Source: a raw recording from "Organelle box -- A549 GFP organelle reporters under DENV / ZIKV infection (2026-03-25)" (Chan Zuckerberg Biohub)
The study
Live A549 human lung adenocarcinoma cells, each well carrying one GFP-tagged organelle marker, were imaged in 3D every 6 h on a spinning-disk confocal in two uninfected wells, a Dengue-infected well and a Zika-infected well. The collection allows organelles and cell form to be compared with and without infection.

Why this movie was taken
It is one field of uninfected control well B3, from the ACTB (actin cytoskeleton) reporter set: 15 uninfected, 6 Dengue and 8 Zika fields. Left panel: meant for GFP-ACTB, but GFP was not recorded in any of the four frames, so its blackness is missing data, not absence of actin signal. Right panel: label-free phase, one plane of a volume reconstructed from brightfield. Four frames, at 0, 6, 12 and 18 h after the first; filming began a few hours after virus was added to the infected wells. Scale 0.353 µm per pixel. Cells can move, divide or detach unseen between frames. No drift or focus correction was added. Fields of one well may overlap and are not independent replicates. Nobody chose this field for what it shows.

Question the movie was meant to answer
How do the number, shape, arrangement and phase texture of uninfected cells compare across the four time points, as a reference for the infected wells?

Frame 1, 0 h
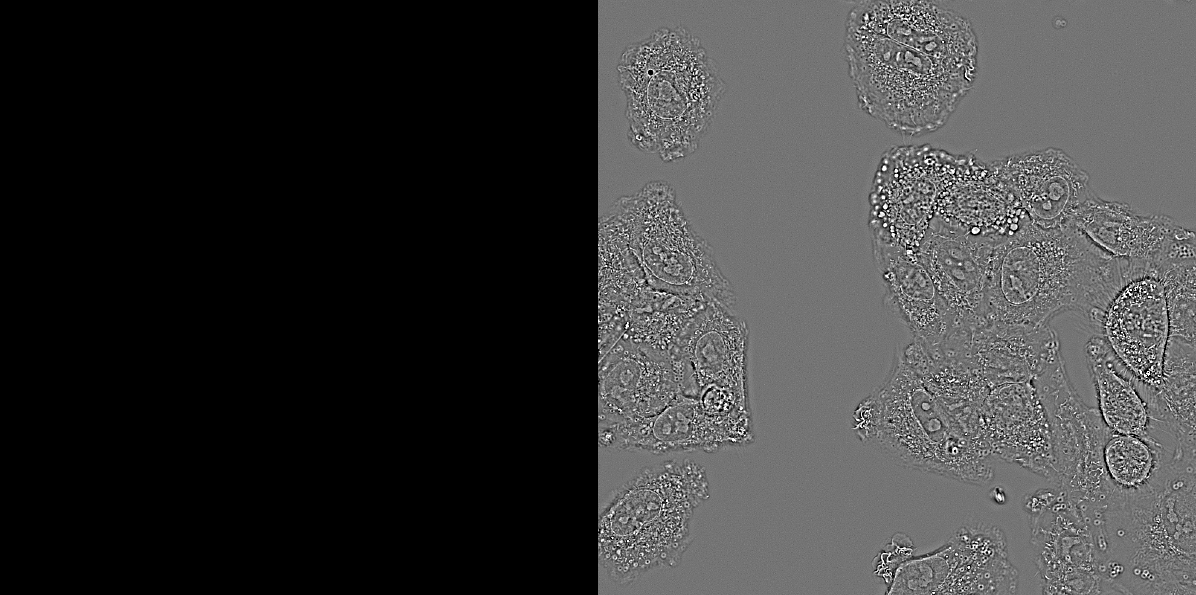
These are A549 cells, an epithelial line from a lung adenocarcinoma with some alveolar type II character, growing as a sub-confluent layer. They spread by pushing out actin-driven lamellipodia, hold to the substrate and to each other through adhesions, and round up to divide. This uninfected well tests how much cell number, shape and texture change over 18 h without virus. GFP-ACTB was not recorded, so actin can only be inferred from cell form; phase contrast here comes from differences in refractive index.

The population is mostly well spread and intact: cells form two islands separated by bare substrate, plus a few loners, and most show smooth oval nuclei with prominent nucleoli amid granular cytoplasm. Folded, ruffle-like membrane at some free margins suggests active protrusion, while the left island's straight free edge is probably held taut by contractile actin. Cells are not uniform. Two neighbours are packed with large refractile droplets, probably lipid or storage vesicles. On the right, a few compact cells, one fringed with fine fibres, stand out from the flat sheet; they could be retracting, preparing to divide or poorly attached, and no condensed chromosomes are evident. A round, vesicle-filled body in the left island may be a dying or engulfed cell. Such variation therefore exists without infection.

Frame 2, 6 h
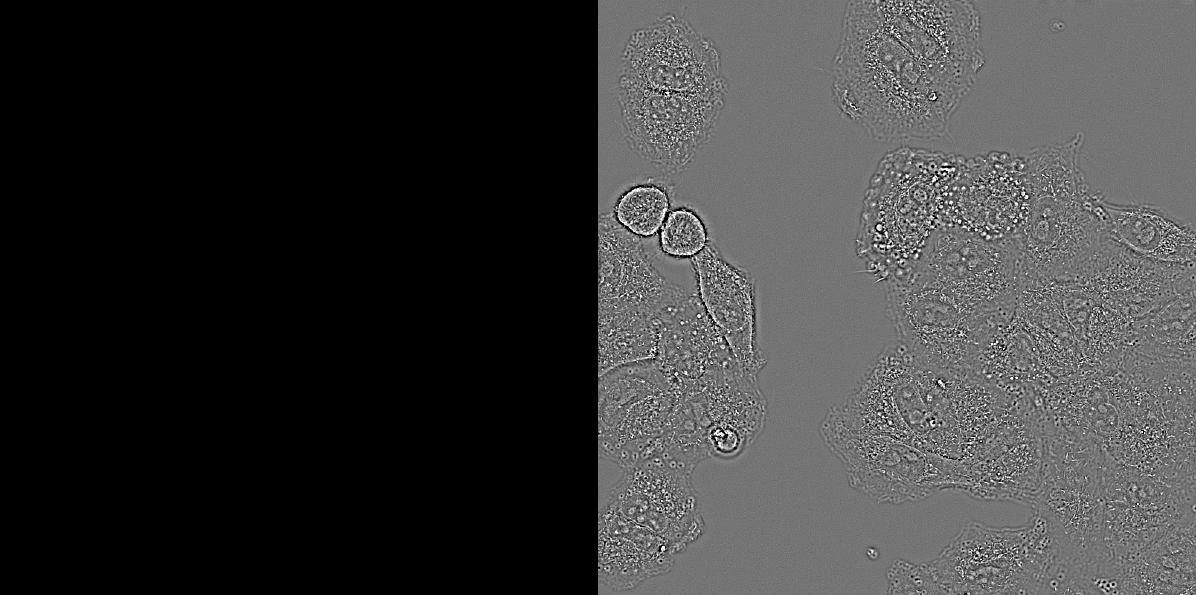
The uninfected cells are still proliferating and spreading, and the area they cover rises from about 55% to 62% of the field. Where a single cell stood at the upper left, two cells now share a straight boundary, best explained by a division since 0 h. The lower-left cell, which had one large nucleus, has likewise become two cells with a thin boundary between their nuclei; they are probably sisters, although a cell could have entered across the field edge. At the tip of the left island, two touching round cells, about 17 and 18 µm wide, are probably daughters just out of mitosis that have not yet respread. A spindle-shaped cell lies against them. No mitosis was itself captured.

In the right island, the compact cells are gone and flat cells fill the cleft beside them. Those cells probably respread, perhaps after dividing, while neighbours advanced by lamellipodia; detachment cannot be excluded. This makes a temporary rounded state likelier for them than lasting poor attachment. The lower-left cells now meet the left island, so contacts are extending there too.

The droplet-laden neighbours keep dense contents, so these stores can last for hours. The round, vesicle-filled body now sits at the left island's free edge, which fits a dying cell or its remains being carried or shed. Nuclear outlines are fainter and many granules now have dark centres, so a shifted focal plane is likelier than cell flattening.

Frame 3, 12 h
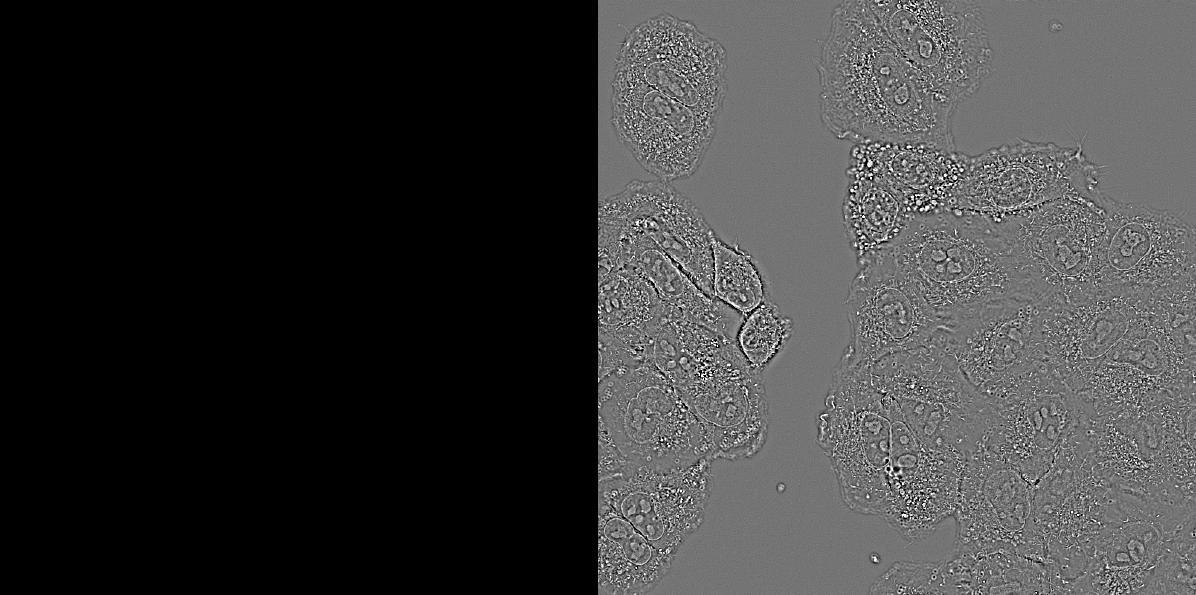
The uninfected cells are finishing one division and probably completing another. At the left island's tip, the two round cells have been replaced by two flat cells with nucleoli-bearing nuclei, consistent with daughters re-entering interphase, rebuilding adhesions and spreading. The neighbouring spindle-shaped cell has given way to two small, touching, still compact cells, probably its own daughters, although tracking across the gap is uncertain. The lower-left pair now shows mirror-image nuclei pressed against a sharp common boundary, which strengthens the sister reading; one of these nuclei is deeply two-lobed. The upper-left pair's nuclei also lie close together, about 10 µm apart, but a fine boundary still runs between them, so two daughters are likelier than one binucleate cell.

The right island has filled concave parts of its margin, and the droplet-laden cells now meet the pair above. Ruffled edges fit lamellipodial advance, while crowding probably helps; cells now cover about 69% of the field. Two cells at the edge are densely filled with droplets and a third, spread beside them, carries a few along its margin. One droplet-rich cell may have divided and shared its stores, or a neighbour may have gained some. The vesicle-filled body is no longer visible; it may have been digested or shed, or lie out of plane.

Nuclei are crisp again across the field, so their fading at 6 h was probably focal rather than flattening.

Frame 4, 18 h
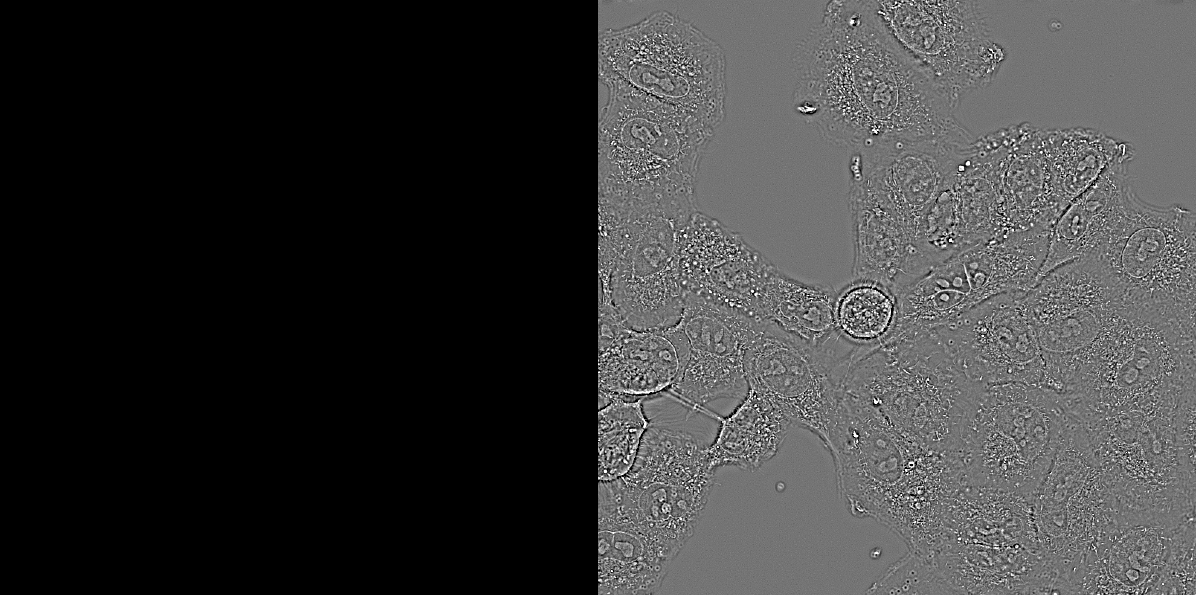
The two islands have joined. Cells from both sides have advanced across the bare strip and now touch, probably by lamellipodial crawling, with proliferation adding cells; they cover about 75% of the field. Smooth concave edges beside the new bridge suggest contractile actin pulled taut between adhesions. The upper-left pair has merged broadly with the left island, and its nuclei have moved from about 10 to 20 µm apart.

Division continues. Inside the right island, two mirror-image nuclei face each other across a new straight boundary, probably fresh daughters. A smooth round cell at the junction, held by fine retraction fibres and without a clear nuclear outline, is probably mitotic. The lack of a visible chromosome plate weighs little, since a metaphase cell in another uninfected well shows its plate in GFP-actin but not in phase. That cell was wider, however (about 21 against 18 µm), so a new daughter or a detaching cell remains possible.

The left island has also lost cohesion: a gap has opened where flat cells lay, bordered by compact cells. A straight thread about 18 µm long, with a knob at its midpoint, spans it. This is most likely a late cytokinetic bridge with its midbody, still awaiting abscission, though a membrane nanotube could look similar.

The densely droplet-filled cells are no longer recognisable. Flat, droplet-poor cells lie at their site, while droplets remain along neighbouring margins and in a small crescent-shaped body; a cell in the bridge's left arm also carries some. The droplets may have been consumed or released, or their hosts may have moved or detached.

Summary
A549 cells build an epithelial sheet by coupling growth to movement. Actin-driven protrusion extends free margins, adhesions hold cells to substrate and neighbours, and division adds cells that round up and then respread. Actin's role is inferred, because GFP-ACTB was not recorded.

At 0 h, two islands and a few separate cells were mostly flat, with compact cells beside a cleft in the right island. By 6 h, flat cells filled that cleft, two cells stood where one had been at both the upper left and lower left, and two round, touching cells, probably daughters, sat at the left island's tip. By 12 h, flat cells occupied that site and a new compact pair lay next to it. By 18 h, the islands had joined, probably by crawling and proliferation. A round, probably mitotic cell sat at the junction and a probable sister pair lay inside the right island, while a gap opened inside the left island beside compact cells linked by a thread. The densely droplet-filled cells, present through 12 h, were no longer recognisable.

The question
Partly. Cell-covered area rises steadily, from about 55% to 62, 69 and 75% of the field. By eye, cell number rises from about thirty to about forty, but edge crossing, unclear boundaries and six-hour gaps prevent an exact count or division rate. Most cells stay flat with smooth nuclei and prominent nucleoli (clearest at 0, 12 and 18 h), though a few nuclei are lobed or crossed by sharp ridges at 12 and 18 h; compact or round cells appear in every frame. Arrangement changes most: the islands are separate from 0 to 12 h and joined at 18 h. Cytoplasm stays granular; dense droplet packing lasts only to 12 h, with looser droplets remaining, and softer nuclear texture at 6 h is probably focal. Uninfected cells thus round, retract and vary in texture, so these features alone cannot indicate infection. Two fields of the other uninfected well also gained cover, by different amounts (40 to 84% and 50 to 80%), so one field cannot set a baseline, and this one gives no actin readout.

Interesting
1. Two neighbouring cells were packed with droplets at 0 h; by 12 h two packed cells lay beside a third with fewer, and by 18 h none was packed. This could mean sharing at division, lipid use, secretion of lamellar body-like stores, or cell movement or loss. Simple lipid droplets are the likelier content: in A549 monolayers in Ham's F12, droplets at day 11 showed no multilamellar bodies, which appeared by day 21 (PMC5085087). Confidence is high for the change, low for its cause. Test with frequent imaging, a neutral-lipid dye, a lamellar-body marker and a lipolysis inhibitor.

2. Many rounded cells and probable daughters lay at margins or the junction (6, 12, 18 h), but a probable sister pair also appeared inside the right island at 18 h. Free space may favour division, although rounding is also easier to see there. Confidence is low. Test by mapping a cell-cycle reporter and histone-labelled mitoses against distance from the edge.

3. The 18 µm thread at 18 h, with a knob at its midpoint, spans a new gap in the left island. A persistent midbody bridge could mean that daughters separate before abscission; in HeLa cells, pulling on the bridge delays abscission (PMC9730121). A nanotube, known in A549 cells (PMC10427768), or a retraction tether is also possible. Confidence is moderate for a bridge. Test with minute-scale imaging and tubulin, CEP55 and actin labels.

